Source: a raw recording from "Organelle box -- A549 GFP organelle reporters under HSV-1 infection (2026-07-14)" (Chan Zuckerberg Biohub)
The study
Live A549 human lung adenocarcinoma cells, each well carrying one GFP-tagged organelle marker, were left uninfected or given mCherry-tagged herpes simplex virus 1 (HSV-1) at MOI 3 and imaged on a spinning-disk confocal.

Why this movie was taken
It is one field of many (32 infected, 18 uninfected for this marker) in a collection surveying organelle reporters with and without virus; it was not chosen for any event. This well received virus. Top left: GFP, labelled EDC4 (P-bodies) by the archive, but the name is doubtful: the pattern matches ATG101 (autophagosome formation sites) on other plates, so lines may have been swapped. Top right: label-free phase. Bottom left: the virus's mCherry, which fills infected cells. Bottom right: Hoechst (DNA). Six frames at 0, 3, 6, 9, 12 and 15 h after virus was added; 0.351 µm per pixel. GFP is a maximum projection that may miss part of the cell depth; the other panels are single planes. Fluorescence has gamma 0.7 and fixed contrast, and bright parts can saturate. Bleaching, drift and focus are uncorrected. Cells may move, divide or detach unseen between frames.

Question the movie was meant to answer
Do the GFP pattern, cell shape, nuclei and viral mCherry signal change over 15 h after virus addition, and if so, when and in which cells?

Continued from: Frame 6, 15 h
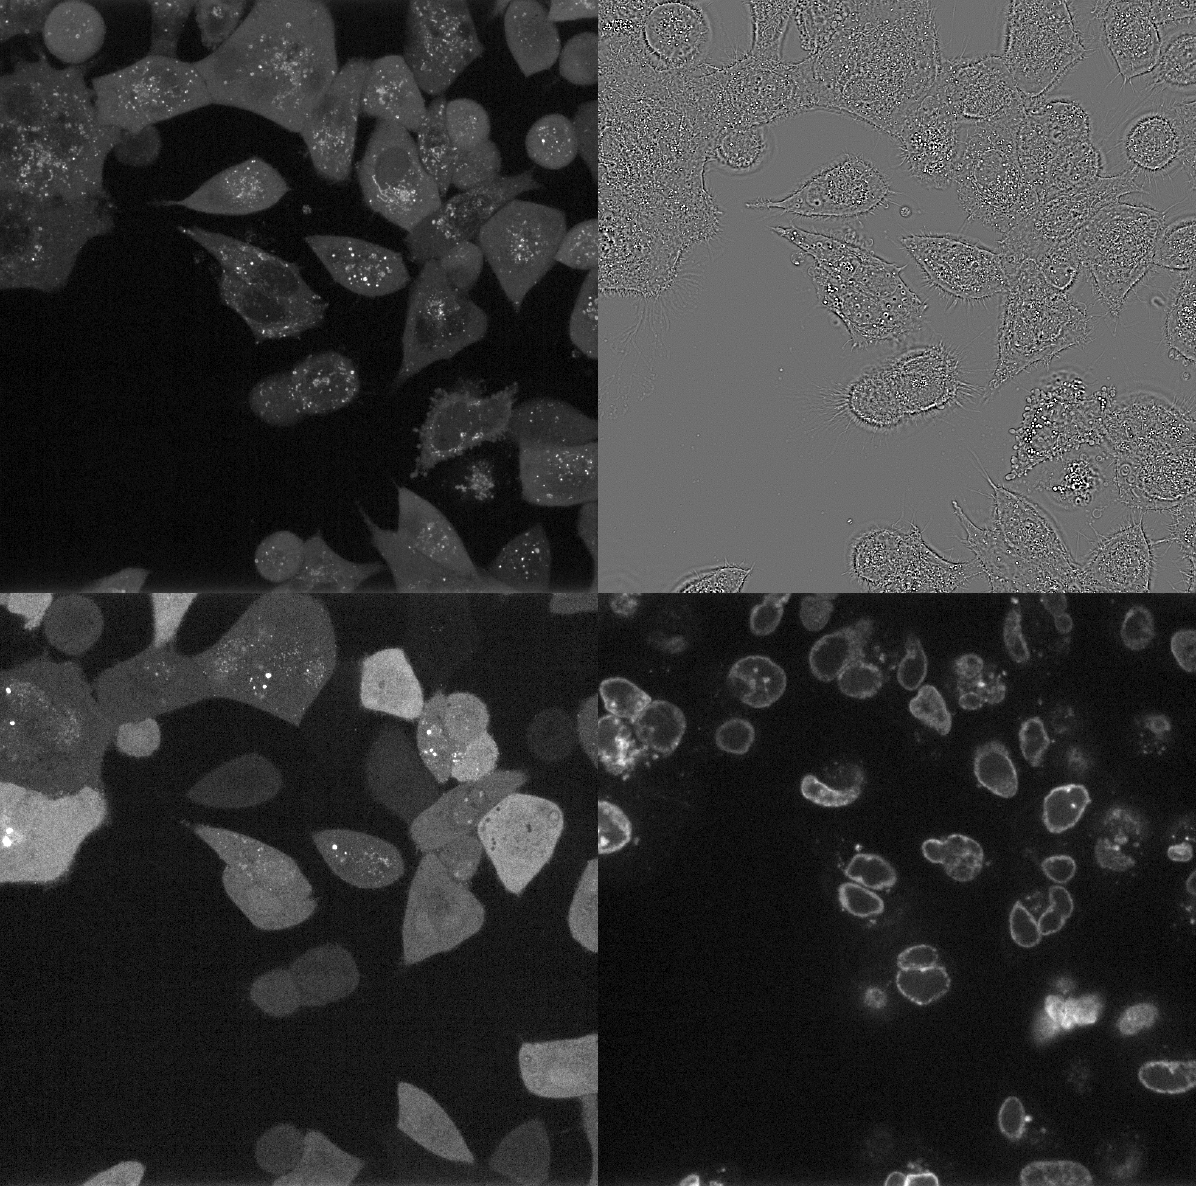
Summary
HSV-1 delivers its genome to the nucleus, expresses its genes there and replicates, and the mCherry reports viral expression. At 0 h, A549 cells form a flat, patchy sheet with GFP puncta beside their nuclei. By 3 h they have retracted, leaving fibres, before any mCherry is detectable. Cell cover continues to fall, from about 70% of the field at 0 h to 54% at 6 h and 42% at 15 h, whereas uninfected cells in three sister fields spread and filled their gaps. A few cells turn positive at 6 h, more by 9 h, and over four-fifths of the cell area by 15 h, as expected from uneven dose and timing, possibly joined by secondary spread. From 6 h, and more sharply by 12 h, many nuclei show Hoechst-bright rims around dark interiors, uncommon in the uninfected fields and consistent with replication compartments pushing chromatin outward (PMC6832731). Individual shapes are mixed: the large cell respreads, and another rounds by 9 h, then elongates by 15 h. One mCherry-dark cell collapses at 9 h and loses its diffuse GFP by 15 h; its ragged neighbour, also dark, has been ragged since 3 h beside a Hoechst mass present at 0 h, which weakens the case for viral killing.

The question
The movie answers much of this with its sister fields. mCherry onset is clear: absent at 0 and 3 h, first in the large, teardrop and small rounded cells at 6 h, then in late starters at 9–15 h. The sheet retracts from 3 h onward, most by 9 h. This and the nuclear rims occur in all three infected fields compared and not to this extent in the uninfected ones, so both go with virus addition; with two wells on each side, a well effect is not fully excluded. Rims appear from 6 h and are widespread at 12–15 h, including in some mCherry-dark cells. The GFP response is least certain: puncta persist, and their number per cell area does not fall as the cells shrink. Typical GFP brightness falls by about 30%, but by 13–22% in uninfected fields too, so bleaching or a shared change probably explains part of it. Doubtful marker identity prevents concluding that P-bodies or autophagy changed.

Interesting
1. Nuclear mCherry specks are uncoupled from overall brightness. They are already inside the large cell's nucleus at 6 h; the dim, broad upper cell has many at 12 h and fewer at 15 h, while its bright elongated neighbour has almost none. They may be viral assembly sites or aggregates; fluorescently tagged VP26 capsid protein can aggregate in nuclei (PMC3432071), though this virus's tag is not stated. The pattern is clear, the meaning uncertain. Test with z-stacks and staining for ICP8 and capsid protein.

2. Chromatin rims can precede strong mCherry. The elongated gap cell's nucleus is rimmed at 9 h, when mCherry is barely detectable, and the cell brightens by 12–15 h. Uninfected cells imaged with the same Hoechst panel show few rims, so dye or light toxicity alone is unlikely; nuclear remodelling may outrun the reporter. Confidence is moderate to good. Test with faster imaging and ICP4 staining.

3. GFP exclusion from nuclei weakens in the infected fields. The nuclear-to-surrounding ratio rises here from about 0.6 to 0.9 by 15 h and in two other infected fields to about 0.8, but falls slightly in two uninfected fields. The loss of contrast is well supported; its cause is not. The protein may enter nuclei, or cytoplasm above and below them may fill the projection as cells contract and thicken. Test with single-plane GFP stacks and fractionation, after confirming the tagged gene by sequencing.

